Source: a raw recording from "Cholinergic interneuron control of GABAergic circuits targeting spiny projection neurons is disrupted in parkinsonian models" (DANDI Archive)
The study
Cholinergic interneurons release acetylcholine in the striatum, where it acts on GABAergic interneurons that regulate spiny projection neurons. The authors compare this circuit in healthy and Parkinson's-model mice.

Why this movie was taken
It is one of many repeated trials, collected to compare electrically evoked acetylcholine release between groups. This is a control male mouse (C57BL/6; mouse 1, slice 3, field 2, trial 3), in a 280 µm sagittal brain slice. Two-photon imaging shows GRAB-ACh3.0, a membrane sensor that brightens when it binds extracellular acetylcholine. Left: fluorescence, fixed contrast. Right: dF/F against the 3 s before the pulse, from -20% (black) to +150% (white). The disc is 50 µm across (0.13 µm per pixel); black corners and central dot are unscanned. The clip has 240 frames over 12.28 s, about 0.05 s apart; the recording's last frames are left out. One electrical pulse is logged at 4.95 s, from a bipolar electrode outside the field. Any drug in this trial is not stated. Frames are smoothed over three time points and in space, so onsets blur slightly; fine flicker is photon noise. Motion and bleaching are uncorrected.

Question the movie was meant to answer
Does the acetylcholine signal change around a single electrical pulse in control striatum, and if so when, where and for how long?

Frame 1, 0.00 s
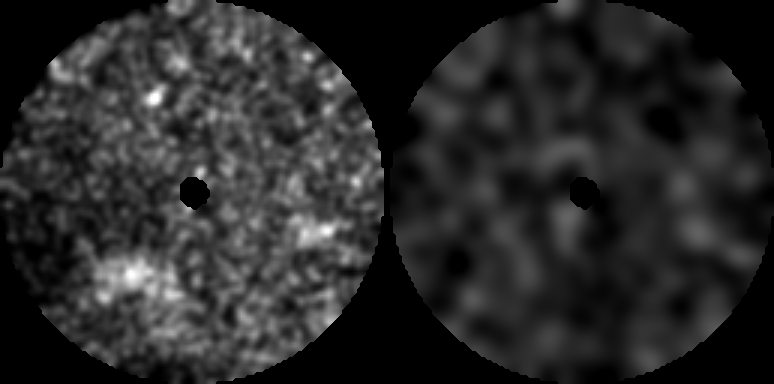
Striatal neuropil is at rest here, nearly five seconds before the pulse. The tissue is a dense mesh of spiny projection neuron dendrites, GABAergic interneuron processes and axons. From other work, cholinergic interneurons are only a percent or two of striatal neurons, yet their branching axons fill this mesh with release sites. They fire spontaneously, and acetylcholinesterase clears what they release quickly. Released acetylcholine excites GABAergic interneurons through nicotinic receptors and so shapes projection neuron output, while muscarinic autoreceptors restrain further release.

GRAB-ACh3.0 sits on cell membranes and reports acetylcholine outside the cells. The pulse should depolarise cholinergic axons directly, and possibly other fibres, testing how much transmitter they release and how long it lasts.

The sensor gives a fine-grained signal throughout the field, as expected from thin, intermingled processes, with a few brighter patches that are probably sensor-rich membrane or autofluorescent material; brightness alone does not mark release sites. Relative to the pre-pulse baseline, the sensor shows only weak, scattered deviations near zero, including the small arc and patch beside the unscanned centre. In a single frame these cannot be separated from photon noise, so no release event is evident. Low tonic acetylcholine may still be present, because dF/F hides any steady level.

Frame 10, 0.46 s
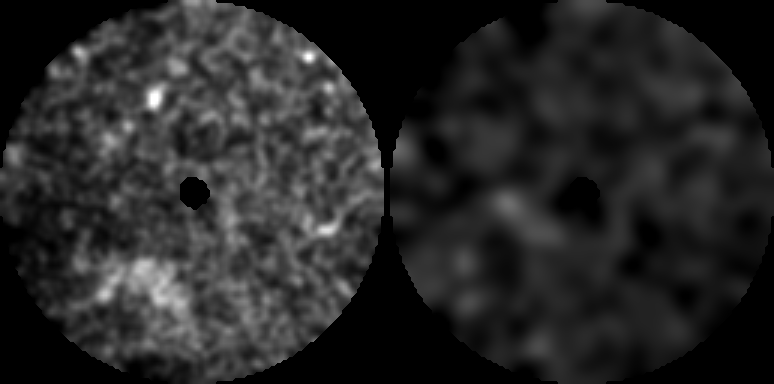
The striatal neuropil stays at rest, with no sign that cholinergic axons released acetylcholine together. The sensor remains near its pre-pulse level across the field. The arc and patch noted beside the unscanned centre are gone within about 0.1 s. In other work, GRAB-ACh3.0 takes hundreds of milliseconds to dim after acetylcholine leaves, so such brief flickers fit photon noise better than release. The faint oblique streak now near the centre is equally weak and, so far, too brief to call an event.

The brightest membrane features, including the compact spot and the broad patch, keep their places without gaining in dF/F, so they probably mark dense sensor or autofluorescence rather than active release sites. Cholinergic interneurons in slices often fire a few times per second. If they are doing so here, their unsynchronised release, rapidly hydrolysed by acetylcholinesterase, could blend into a low tone hidden in the baseline.

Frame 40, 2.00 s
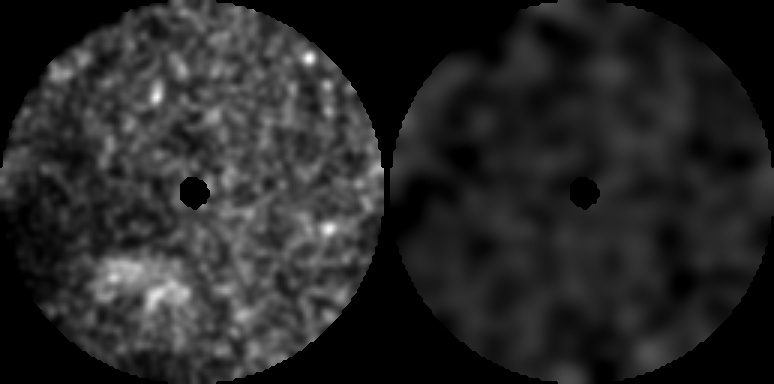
The striatal neuropil stays at rest through 2.00 s, with no detectable coordinated acetylcholine release. The faint oblique streak near the centre is gone by 0.72 s, and a weak patch near the same place at 1.23 s does not hold its position or persist to 1.49 s. Both behave like photon noise, although release too small or local to rise above that noise cannot be excluded.

Across the field the sensor slips by only about 2 points, from roughly +3-4% at the start to +1-2%, as the 3 s reference period begins. Other control trials also lose a few percent over their first seconds, so slight bleaching or settling is a likelier cause than falling acetylcholine tone. If the interneurons were bursting or pausing together, much of the field should brighten or dim faster and further than this, and it does not. Any ongoing firing is therefore probably unsynchronised, with acetylcholinesterase balancing release. The broad bright patch and the dim area at the field's edge also persist, which suggests fixed structures; the dim area could be a cell body or fibre bundle.

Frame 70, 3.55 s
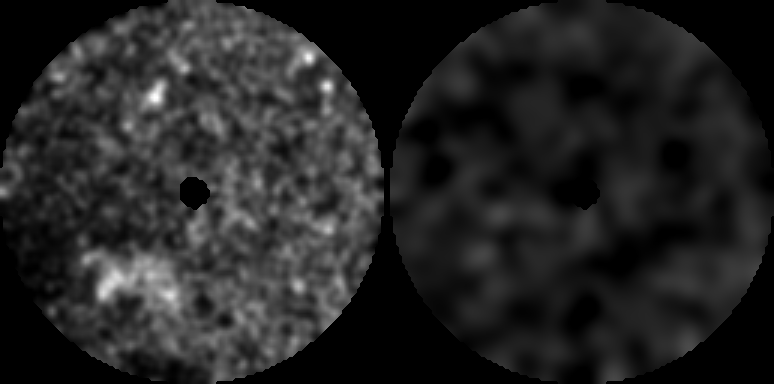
The striatal neuropil shows no coordinated acetylcholine release through 3.55 s, about 1.4 s before the pulse. The sensor's small rises and dips change place from one sampled moment to the next. Even the brightest, near the field's edge at 2.77 s, has largely faded by 3.03 s, so none can be told apart from photon noise. The field looks slightly dimmer in dF/F at 3.55 s, but by no more than this flicker, so it is not evidence of a pause in cholinergic firing.

These moments fall inside the reference period, so values averaging near zero are partly built in; the more useful evidence is that no shared rise or fall develops within it. The arched, sensor-rich patch also holds its position, arguing against appreciable slice drift. With no visible population burst, the cholinergic axons probably approach the pulse without strong recent autoreceptor inhibition or vesicle depletion, though tonic release could still engage muscarinic autoreceptors.

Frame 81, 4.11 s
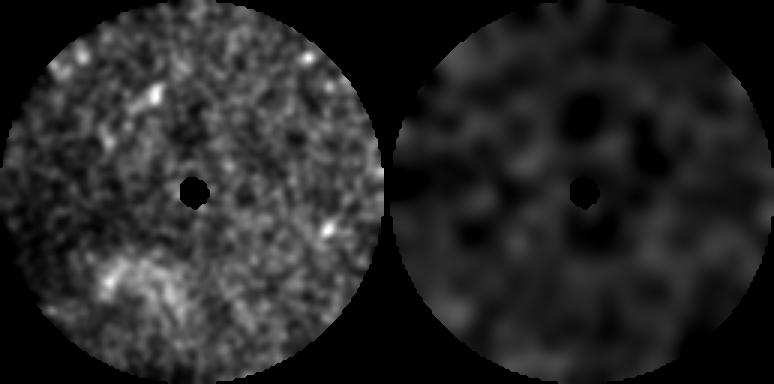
The striatal neuropil remains at rest less than a second before the pulse, with no coordinated acetylcholine release. The slight dimming at 3.55 s does not deepen or last, which supports reading it as flicker rather than a pause in cholinergic firing. A weak rise near the field's edge, beyond the arched sensor-rich patch, recurs from 3.90 to 4.11 s. It shifts and barely outlasts the temporal smoothing, in dim tissue where few photons inflate dF/F, so it is not convincing local release.

The compact bright spot repeatedly appears at one end of a faint oblique row of beads, clearest at 3.65 and 4.01 s. The row keeps its place without a sustained dF/F gain, so it is probably a thin sensor-bearing dendrite or axon; beading alone does not make it cholinergic. Acetylcholine tone, whatever its hidden absolute level, therefore looks stable, giving the evoked response a steady reference.

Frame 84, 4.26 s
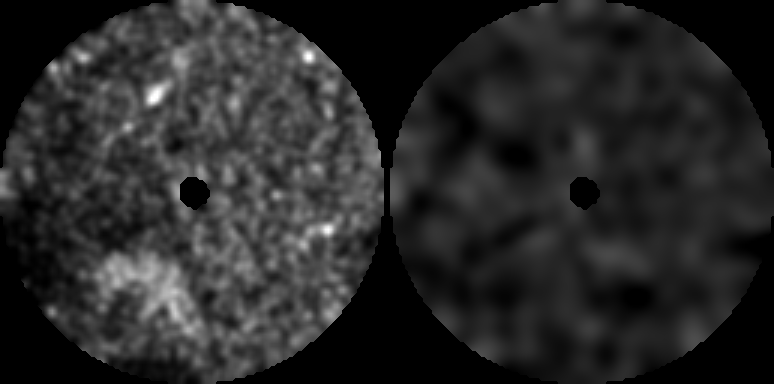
The striatal neuropil is still at rest about 0.7 s before the pulse, with no coordinated change in extracellular acetylcholine. The weak rise beyond the arched sensor-rich patch shifts along the field's edge at 4.16 s and is essentially gone by 4.26 s, supporting the view that it was noise in dim tissue. The dips around the unscanned centre at 4.11 s also fill in within about 0.1 s, while new ones appear elsewhere. A real fall in acetylcholine would probably not reverse so fast or stay so patchy, given how slowly the sensor unbinds and how readily the transmitter diffuses.

The oblique row of beads beside the compact spot is visible again at 4.21 and 4.26 s, in the same place and without a matching dF/F gain. This fits a fixed sensor-bearing process, though its cell type remains unknown. Cholinergic tone therefore still looks steady, within what this noise can reveal.

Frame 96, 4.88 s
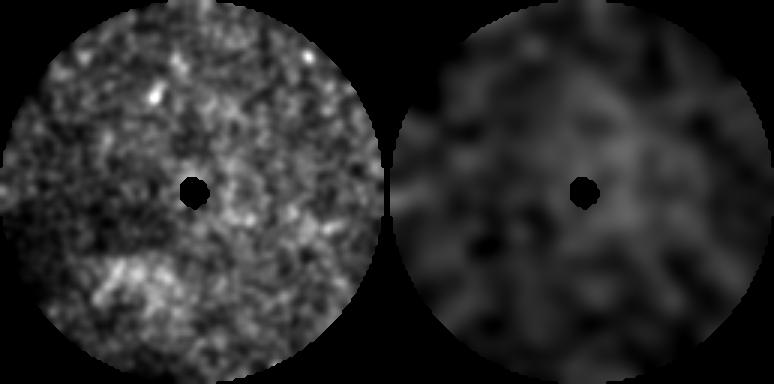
The striatal neuropil may be showing the first edge of a coordinated acetylcholine rise. Through 4.83 s the sensor only flickers weakly around baseline, but at 4.88 s it brightens over a broad, continuous region around the unscanned centre, to about +25% nearest it, while the outer field is nearly unchanged and the whole field averages about +6%. Earlier flickers were small and scattered, so many neighbouring membranes now seem to be binding acetylcholine together, as expected if numerous cholinergic varicosities release at once.

The rise appears about 0.07 s before the logged pulse, but three-point smoothing mixes in the next time point, which spans the pulse. It is therefore probably the blurred onset of evoked release rather than anticipation. The central bias is not evidence of a local source: three other control trials also brighten first around the centre, as they should if each scan ends there and so samples it later. For the same reason, the lack of gain in the off-centre arched patch and compact spot says little yet about how they respond.

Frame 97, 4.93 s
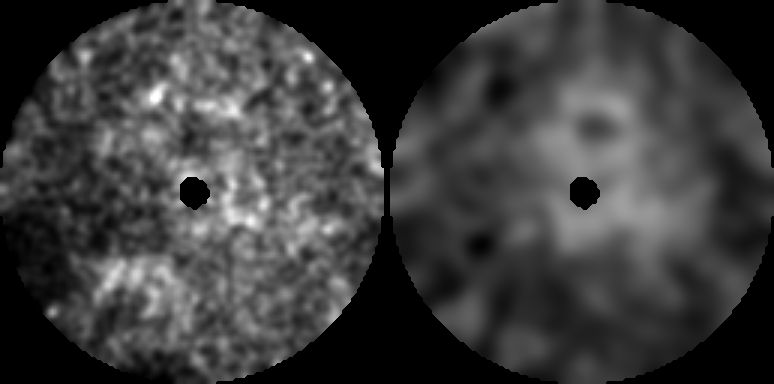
The cholinergic axons are now releasing acetylcholine together: the rise suspected at 4.88 s has grown instead of fading. Around the unscanned centre, GRAB-ACh3.0 climbs from about +25% to +60-70% within 0.05 s, well above any earlier flicker, and the field average reaches about +26%. The pulse has probably fired many axons at once, so that their varicosities release acetylcholine faster than acetylcholinesterase can remove it.

The label still precedes the logged pulse by about 0.02 s, but this time point lasts about 0.05 s and so includes the pulse; evoked release remains the best reading. The rim has gained only about +16%. Other control trials show the same centre-first order, which fits a scan that ends at the centre, after the pulse, rather than transmitter spreading outward. The arched patch gains less still.

A hollow a few micrometres wide, about 8 µm from the centre, stays dim in both frames. It could be a small profile with little responsive membrane, but smoothing makes the two frames share data, so noise remains possible.

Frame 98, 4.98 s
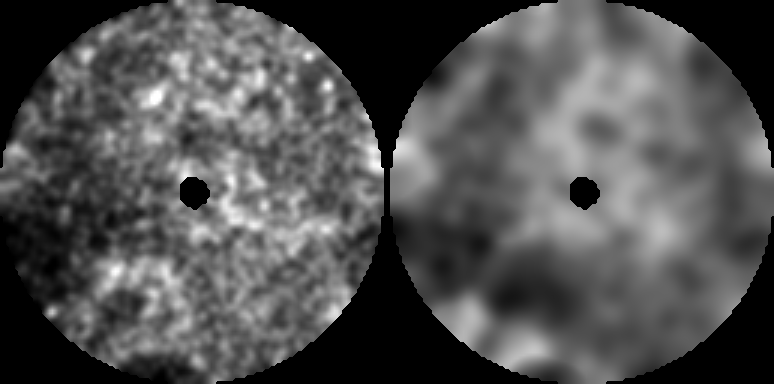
The evoked acetylcholine rise now spans most of the field, about 0.03 s after the logged pulse. GRAB-ACh3.0 climbs a little further around the centre, to about +80%, while the outer neuropil jumps from about +16% to +45% and the field average doubles to about +50%. Nearly nine-tenths of the field is above +20%, so release sites are probably distributed throughout this mesh, as expected from intermingled cholinergic axons. The outer field's catching up fits scan timing and temporal smoothing, though some diffusion cannot be excluded.

The response is not uniform. The dim area at the field's edge gains only about 10%; scarce sensor alone cannot explain that, because dF/F corrects for sensor amount, so unresponsive background signal or less local acetylcholine is needed. The bright arched patch and its interior also gain only about 10%. At roughly 10 µm across they could be a cell body. Its fluorescence rises less than its neighbours' in absolute terms too, so dilution by autofluorescence is not enough; probably much of its sensor lies inside the cell or is out of reach of acetylcholine. The small hollow beside the centre persists but is filling in, so it is probably noise or a weakly responding profile rather than an acetylcholine-free pocket.

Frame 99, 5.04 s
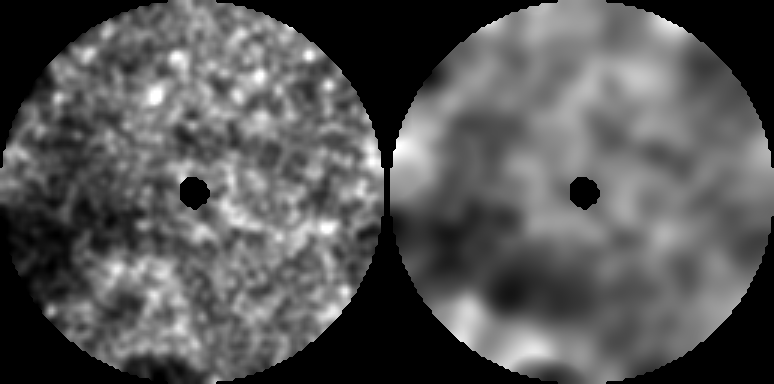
The evoked acetylcholine response peaks about 0.09 s after the logged pulse, at about +56% averaged over the field. GRAB-ACh3.0 is already easing around the unscanned centre, from about +80% to +70-75%, while the outer neuropil is still climbing, to about +60%, and a few patches at the field's edge pass +120%. The centre leads both the rise and the fall, as in other control trials, so scan order explains this better than spread. The rise is therefore over within about 0.1 s, as expected from one brief, synchronous discharge of cholinergic axons, and acetylcholinesterase has probably begun clearing the transmitter.

Some of the strongest edge gains border dim tissue, where a low baseline inflates dF/F, so they are not convincing release hotspots. The dim area and the arched patch's interior still respond weakly, supporting a fixed difference in structure or sensor. The hollow beside the centre has nearly filled in, which favours noise over a discrete profile.

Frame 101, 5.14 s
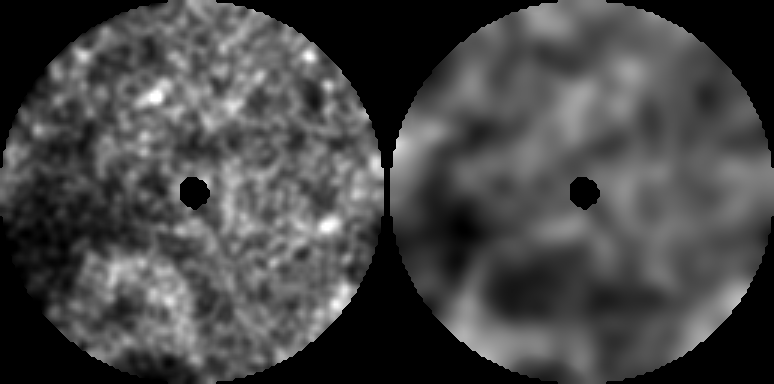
Acetylcholine clearance now outpaces release, and the evoked response is falling by 0.19 s after the logged pulse. GRAB-ACh3.0 dims across most of the field in two successive steps, from a field average of about +56% at 5.04 s to +48% and then +37% at 5.14 s, a shared fall far larger than the earlier flicker. The signal turned over with no sustained plateau and no sign of a second release wave. Acetylcholinesterase is probably hydrolysing the transmitter while diffusion dilutes it: in other work on striatal slices, inhibiting the enzyme prolonged GRAB-ACh3.0 transients after a single pulse without changing their peak (PMC13449880).

The decline is uneven: the strongest edge patches lose much of their gain, while an elongated patch about 10 µm from the centre stays near +80%. It was already among the brighter patches at 4.98 s. The pattern of strong and weak patches also matches between moments that share no smoothed data, as it never does at rest, so noise alone is unlikely. More responsive membrane or slower local clearance could explain it. The arched patch's interior and the dim area still respond weakly, as before.

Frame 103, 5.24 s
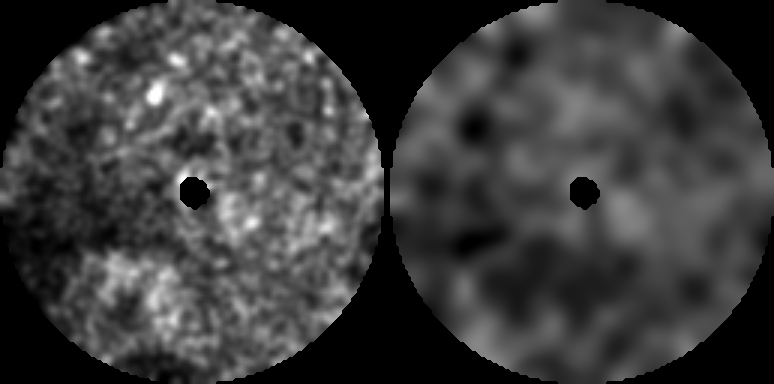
The striatal neuropil keeps clearing the evoked acetylcholine. By about 0.29 s after the pulse, GRAB-ACh3.0 has dimmed across most of the field to an average of about +25%, under half its peak but still well above baseline; near the centre it is closer to +40%. No second rise appears, so the cholinergic axons show no sign of a second synchronous discharge. Acetylcholinesterase, helped by diffusion, has probably removed much of the free transmitter already.

The field takes about 0.17 s to lose half its peak, so the sensor can unbind at least that fast, and sensor unbinding need not be what limits the fall.

The elongated patch about 10 µm from the centre is fading too but stays near +60%, and another patch beside the centre is about as bright. Both were strong responders from the start, so they probably mark more responsive membrane or somewhat slower local clearance; the movie cannot tell which. A small round spot nearer the edge falls to about baseline, but one so small could be noise.

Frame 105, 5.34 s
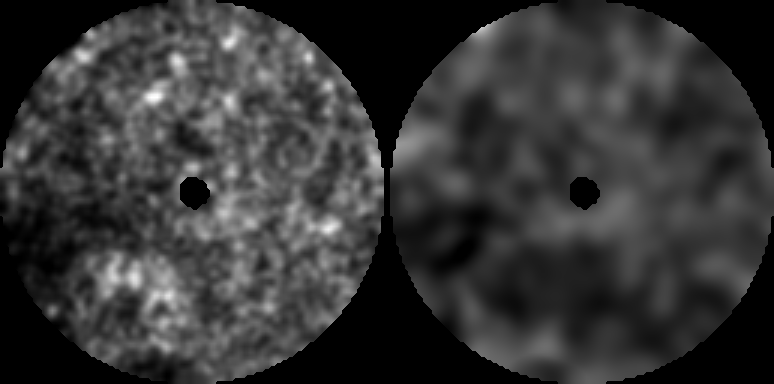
The striatal neuropil is still clearing the evoked acetylcholine, but more slowly. By about 0.39 s after the pulse, GRAB-ACh3.0 has eased to a field average of about +17%, losing roughly 8 points in 0.1 s, compared with about 12 over the previous 0.1 s. This slowing fits a roughly exponential decay with a time constant near 0.3 s: acetylcholinesterase and diffusion have less transmitter left to remove, and sensor unbinding may add to what remains. Some late, unsynchronised release could also contribute, but no second shared rise appears.

The signal fades broadly together, with no front retreating toward a source, as expected if release and hydrolysis are both distributed through the mesh. A band beside the centre stays brighter, while the arched patch and the dim area are near baseline, having responded weakly throughout. The small round spot smears out and partly fills in, supporting noise. The edge patch that stands out at 5.34 s is not new: it was among the strongest responders at the peak and has not fully faded. It rises slightly again here, from about +45% to +65%, but by no more than the flicker expected of so small a patch, so it is not convincing local release.

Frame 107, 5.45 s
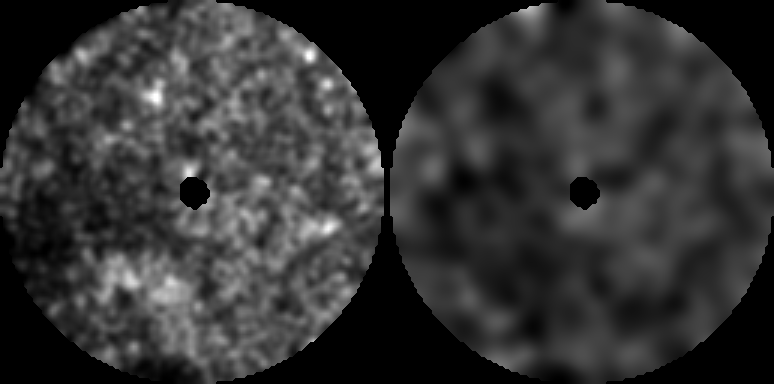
The striatal neuropil is nearing the end of acetylcholine clearance, and the evoked response is now a shallow tail. By about 0.5 s after the pulse, GRAB-ACh3.0 averages about +14% over the field, only about 3 points lower than 0.1 s earlier, which continues the slowing decay. Sensor unbinding could contribute to this tail, but another control trial lost nine-tenths of its signal within 0.4 s of its peak, so the sensor itself can dim faster than this. A little lingering or unsynchronised acetylcholine is therefore also plausible. No shared rebound suggests another population discharge.

The edge patch that stood out at 5.34 s fades by 5.45 s while another brightens elsewhere on the rim. Both lie where the evoked response was already strong, and each swings about as much as a small patch should in this noise, so neither is convincing local release. The band beside the centre also weakens, although neuropil on the side away from the dim area stays slightly above baseline.

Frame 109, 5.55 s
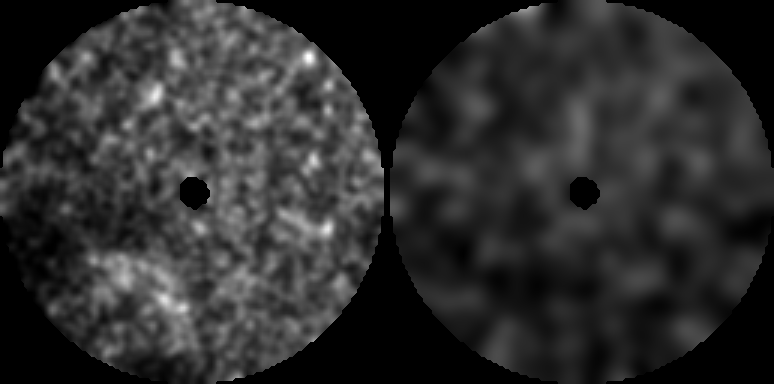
The striatal neuropil has cleared nearly all of the evoked acetylcholine about 0.6 s after the pulse. GRAB-ACh3.0 slips from a field average of about +14% to +8%, about one-seventh of its peak and no larger than the flicker of single patches, so the remaining response is readable mainly as a field-wide average. The compact spot and arched patch hold their places, which argues that transmitter removal, rather than focus drift, produced the decay.

The field as a whole has not dropped below baseline. If the interneurons paused after the pulse, as cholinergic neurons can in other work, their tonic release would fall, but the tail of the response could still mask such a dip, or the tone may be too low to reveal it.

A short streak near the centre stays brighter at 5.50 and 5.55 s. It overlaps the elongated patch that responded strongly earlier, so it could be a last trace of that patch's response, but smoothing links those moments and it is not convincing residual release. The weak spots around the arched patch keep changing shape, which fits noise.

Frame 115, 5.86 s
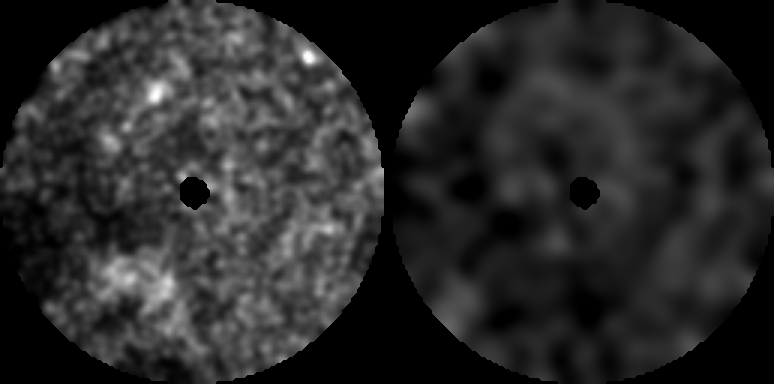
The striatal neuropil is almost back to resting acetylcholine about 0.9 s after the pulse. GRAB-ACh3.0 eases from a field average of about +8% to +3%, far more slowly than the early fall, so clearance is essentially complete. A few percent of sensor may still be unbinding, or release may be slightly above its earlier tone; this signal cannot separate them.

Dips beside the centre, toward the dim area, deepen from 5.75 to 5.86 s. A pause in cholinergic firing should lower the whole field, since the axons intermingle, but most neuropil stays at or just above baseline. These dips lie in dim tissue and last little longer than the smoothing, so noise is likelier.

The oblique row of beads beside the compact spot stands out again from 5.70 s, in its pre-pulse place and without a dF/F gain. This supports a fixed process and a stable focal plane, so the return to baseline probably reflects transmitter removal.

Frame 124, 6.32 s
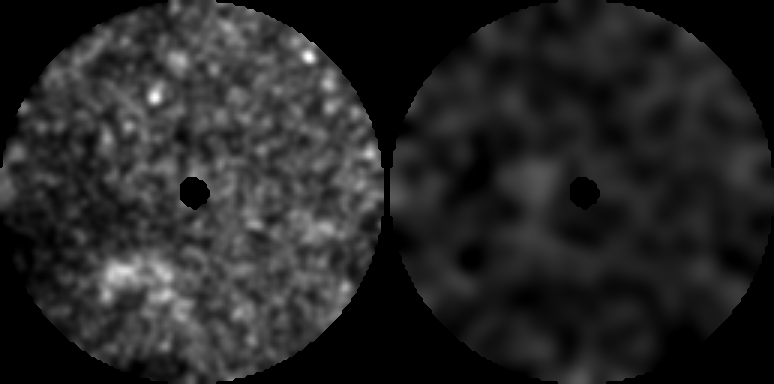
The striatal neuropil has returned to resting acetylcholine. GRAB-ACh3.0 settles from a field average of about +3% to within noise of baseline by about 1 s after the pulse and is still there at 1.4 s. The single pulse therefore raised acetylcholine only transiently: three-quarters of the peak signal was gone within about half a second, and the faint tail faded over roughly the next half second. Release and acetylcholinesterase are probably back in their pre-pulse balance.

The dips toward the dim area at 5.86 s largely fill in by 5.96 s, while others appear elsewhere, supporting noise. No shared undershoot beyond that noise develops, so there is no evidence of a cholinergic pause, although low tone could hide one.

Neuropil between the centre and the dim area brightens again at 6.27 and 6.32 s. Weak patches recur near there from 5.86 s, but they change shape and nearly vanish at 6.06 s. Small spontaneous release is possible, but noise remains likelier.

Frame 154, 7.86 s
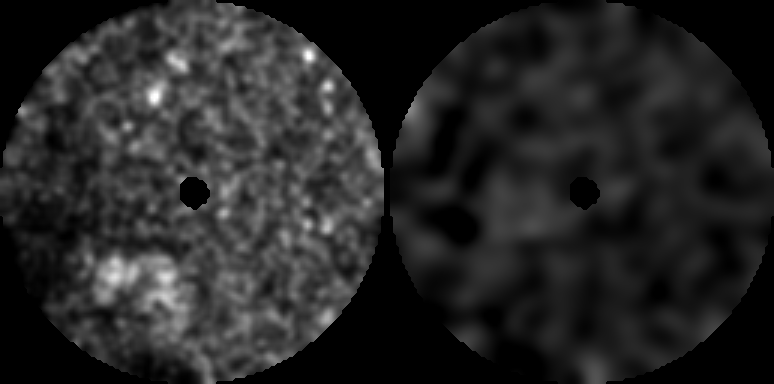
The striatal neuropil stays at resting acetylcholine through 7.86 s, about 2.9 s after the pulse, so the single stimulus left no visible lasting change in tone. GRAB-ACh3.0 remains within a few percent of baseline over most of the field. A second discharge as large as the evoked one should have been caught at these quarter-second samples, because that response was still about +30% after 0.29 s. The cholinergic axons therefore show no comparable rebound or network-wide burst, although smaller or unsynchronised firing could continue unseen.

Neuropil between the centre and the dim area brightens broadly again at 7.86 s, but it was patchy or dark at 6.58-7.09 s and held only small spots at 7.35-7.60 s. Sharp dips appear beside it in the dim tissue, so photon noise remains likelier than a local release site. The row of beads reappears at 6.83 and 7.35 s in its old place, and the arched patch also stays put, so loss of focus is unlikely to be hiding a change.

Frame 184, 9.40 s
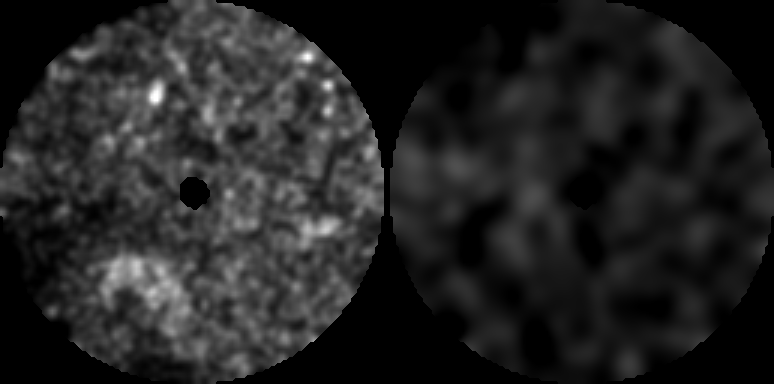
The striatal neuropil remains at rest through 9.40 s, about 4.5 s after the pulse, and the cholinergic axons show no late network-wide discharge. GRAB-ACh3.0 now averages about 2-4% below its pre-pulse level, reached gradually rather than in a step. Other control trials drift down at a similar pace, so slow bleaching is a likelier cause than a lasting fall in acetylcholine tone, though a small fall could be hidden in it. The small rises and dips keep changing place. The broad brightening between the centre and the dim area at 7.86 s breaks up by 8.63 s, and the small patches there at 9.40 s have a different arrangement, which again favours noise over a stable release site.

Tissue at the rim beyond the compact spot dips at 8.12, 8.89 and 9.40 s but recovers at 8.63 s. A local pause in release is unlikely there; few photons or slight movement probably explain it.

The row of beads reappears at 8.63 and 9.15 s in its old place. The arched patch also holds its position, but its hollow is clearer than at 7.86 s, so a tiny focus change cannot be excluded.

